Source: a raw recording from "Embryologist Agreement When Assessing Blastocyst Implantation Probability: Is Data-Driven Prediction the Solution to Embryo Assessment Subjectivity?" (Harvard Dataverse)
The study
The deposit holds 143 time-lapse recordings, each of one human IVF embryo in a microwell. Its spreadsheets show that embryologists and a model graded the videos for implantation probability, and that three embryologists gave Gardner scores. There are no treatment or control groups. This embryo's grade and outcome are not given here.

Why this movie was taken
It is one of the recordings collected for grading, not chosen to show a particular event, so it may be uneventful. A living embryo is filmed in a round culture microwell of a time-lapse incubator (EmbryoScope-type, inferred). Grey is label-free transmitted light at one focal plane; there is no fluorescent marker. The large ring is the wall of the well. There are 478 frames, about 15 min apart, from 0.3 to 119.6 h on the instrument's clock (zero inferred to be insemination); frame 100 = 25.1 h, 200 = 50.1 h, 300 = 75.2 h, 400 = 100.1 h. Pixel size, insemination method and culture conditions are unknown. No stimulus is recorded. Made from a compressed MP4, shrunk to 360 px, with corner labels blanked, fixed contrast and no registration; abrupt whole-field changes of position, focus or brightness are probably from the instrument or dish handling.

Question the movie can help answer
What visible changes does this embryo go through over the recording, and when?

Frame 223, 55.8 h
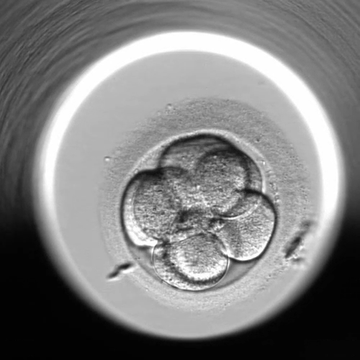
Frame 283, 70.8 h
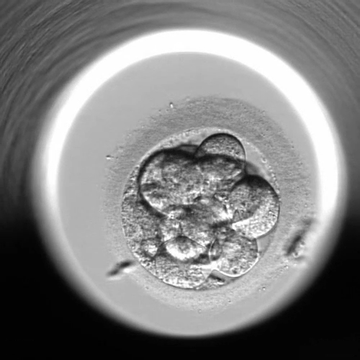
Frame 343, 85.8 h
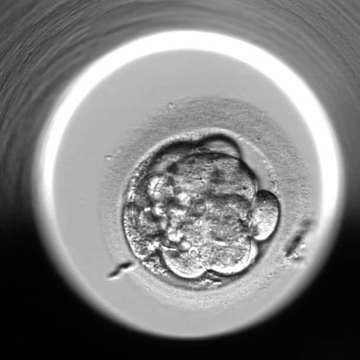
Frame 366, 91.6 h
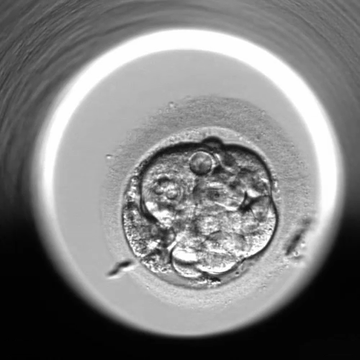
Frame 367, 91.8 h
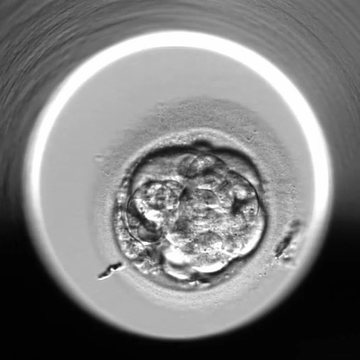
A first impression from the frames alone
One blastomere loses its boundary within one frame during a division wave, yet the embryo forms a blastocyst. Seen: the smooth dark edge present at 64.8 h is lost between 67.1 and 67.3 h. Coarse granular material then fills formerly clear perivitelline space while neighbours stay sharply outlined and keep dividing. Established: mitotic entry raises cortical tension and remodels contacts. Inference: spontaneous lysis at attempted mitosis, with damage kept local. A failed division that fragmented the cell is the alternative. Spontaneous lysis of one cell caught within 15 min is a useful natural ablation.

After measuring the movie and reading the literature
One embryo cell bursts amid its neighbours' divisions
In one of four filmed human embryos, a single cell lost its outline within 15 minutes on day 3 and granular material spread under the embryo's shell, while neighbouring cells kept dividing and the embryo still formed a blastocyst two days later.

No membrane dye, chromatin label or second focal plane exists here, so rupture and mitosis are both inferred from outlines and texture. The case is one cell in one of four movies.

At about 67 h the embryo is in its fourth cleavage wave: bottom, lower-right, top and top-right cells divide between frames 262 and 271. The left outer blastomere keeps a smooth dark outline to frame 268. In 269 the outline is gone and coarse granules lie against the zona, including in a wedge that had been clear.

The change is real and takes one sampling interval. Rim brightness there goes from 82 to 122, the largest step in frames 230-366, with field position, brightness and sharpness unchanged. Tested all round the embryo, five windows pass: four are this event, and one, even larger, is an ordinary neighbouring division. So loss of a dark rim is not enough; the simultaneous granular filling is what marks this cell. Two other movies gave no hits; the third gave seven, which are a whole-embryo shift, compaction and later remodelling.

Had a living cell merely flattened? The bottom cell does blur against the zona around frames 282-289, but gradually, and its edge is back by 290-296. The left region never divides or rounds again and remains as a granular mass to at least 91.6 h. Three results weaken the case. The mass shows an upper margin from about frame 288, so a partly bounded remnant is possible. Rim darkness drifts back into its old range after about frame 310. Texture freezing, 0.32 to 0.70, is not specific. I put lysis at about 85%, with fragmentation or incomplete rupture the main rival.

The mitotic trigger is not shown. The cell is old enough to divide, about 19-20 h, but no furrow or clear rounding was seen. Squeezing by the neighbour dividing in the same interval is also unproven: the cell's edge moved 5-7 px just before, but had been as low in frame 264 without harm. A bright body can be followed with gaps from the zygote to the debris, but may be a polar body.

Damage was local in the sense that neighbours divided and a blastocyst formed; adjacent cells do show vesicles from about 77 h.

The record does not mention the event and the paper was not openly available. The nearest paper opened, PMC6006714, covers blastomere loss after freezing; exclusion of arrested cells before blastocyst formation is also known (PMC10875028). What remains new is only the timing of one unprovoked case.

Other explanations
1. Lysis specifically at attempted mitosis (subset of lysis): about 25%. FOR: expected cell age, about 19-20 h since the third round, within a division wave. AGAINST: 0 furrows and no clear rounding in frames 262-268; chromatin not visible.
2. Fragmentation, or incomplete rupture leaving a bounded remnant: about 12%. FOR: upper margin from about frame 288; membranes below resolution possible. AGAINST: no clearly bounded fragments right after 269; granules spread into clefts in one step.
3. Living cell flattened against the zona: about 3%. FOR: the bottom cell does blur about frames 282-289. AGAINST: that is gradual and its edge is back by 290-296; the left region's original smooth outline is not seen again by eye.
4. Focus, movement, single-plane projection or compression: <1% as the cause of the event, but one plane and 360 px compression could hide thin membranes.
5. Defect marked by a bright body in or over this cell as a contributing cause: about 10%. FOR: a bright body is seen in or over the zygote, lower 2-cell, left 4-cell and left 8-cell blastomere, then in the debris. AGAINST: trace unclear at frames 131-180 and 206-240; near-fixed position (x 146-154, y 246-249) also fits a polar body.

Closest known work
Nearest opened: PMC6006714 (passages): blastomere loss in frozen-thawed cleavage embryos (2,259 of 12,105 cycles), attributed to lysis from ice crystals and osmotic stress. Same: lysed blastomere compatible with further development. Differs: cryoinjury, not filmed. Left as new: only the 15-min timing of an unprovoked event in one embryo.
PMC10875028 (passages; reviews Daughtry et al. 2019): non-dividing aneuploid blastomeres excluded and blastocyst still formed. Differs: exclusion, no rupture in the passages shown.
PMC5575028 (passages): excluded cells after abnormal mitosis, followed by time-lapse. Differs: no lysis in the passages shown.
PMC8356461 (passages): debris left in the zona of EmbryoScope embryos. Differs: origin not timed.
PMC7571684 (passages) and PMC6955588 (passages; abstract): refractile bodies as persistent markers; fewer day-5 blastocysts from RB+ oocytes (45.8 vs 52.2%). Relevant only if the bright body is one.
PMC9116052 (abstract only): blastomere loss after vitrification.

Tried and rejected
Raw frame difference does not single out the event: 34.5 (267-268) vs 33.7 (268-269). The first right-rim control did not track a cell edge; replaced by the all-round test, which showed that an ordinary division can give a larger rim step (+67). Fixed-box texture was contaminated by passing edges. Texture freezing was not specific. An 8 px upper-edge shift read by eye was measured as 5-7 px and is not unique. The bright body as an inherited cause is unresolved. 'Damage kept local': upper-left cells beside the debris contain large round vesicles from about frame 310 (77.6 h), so a bystander effect is neither shown nor excluded.

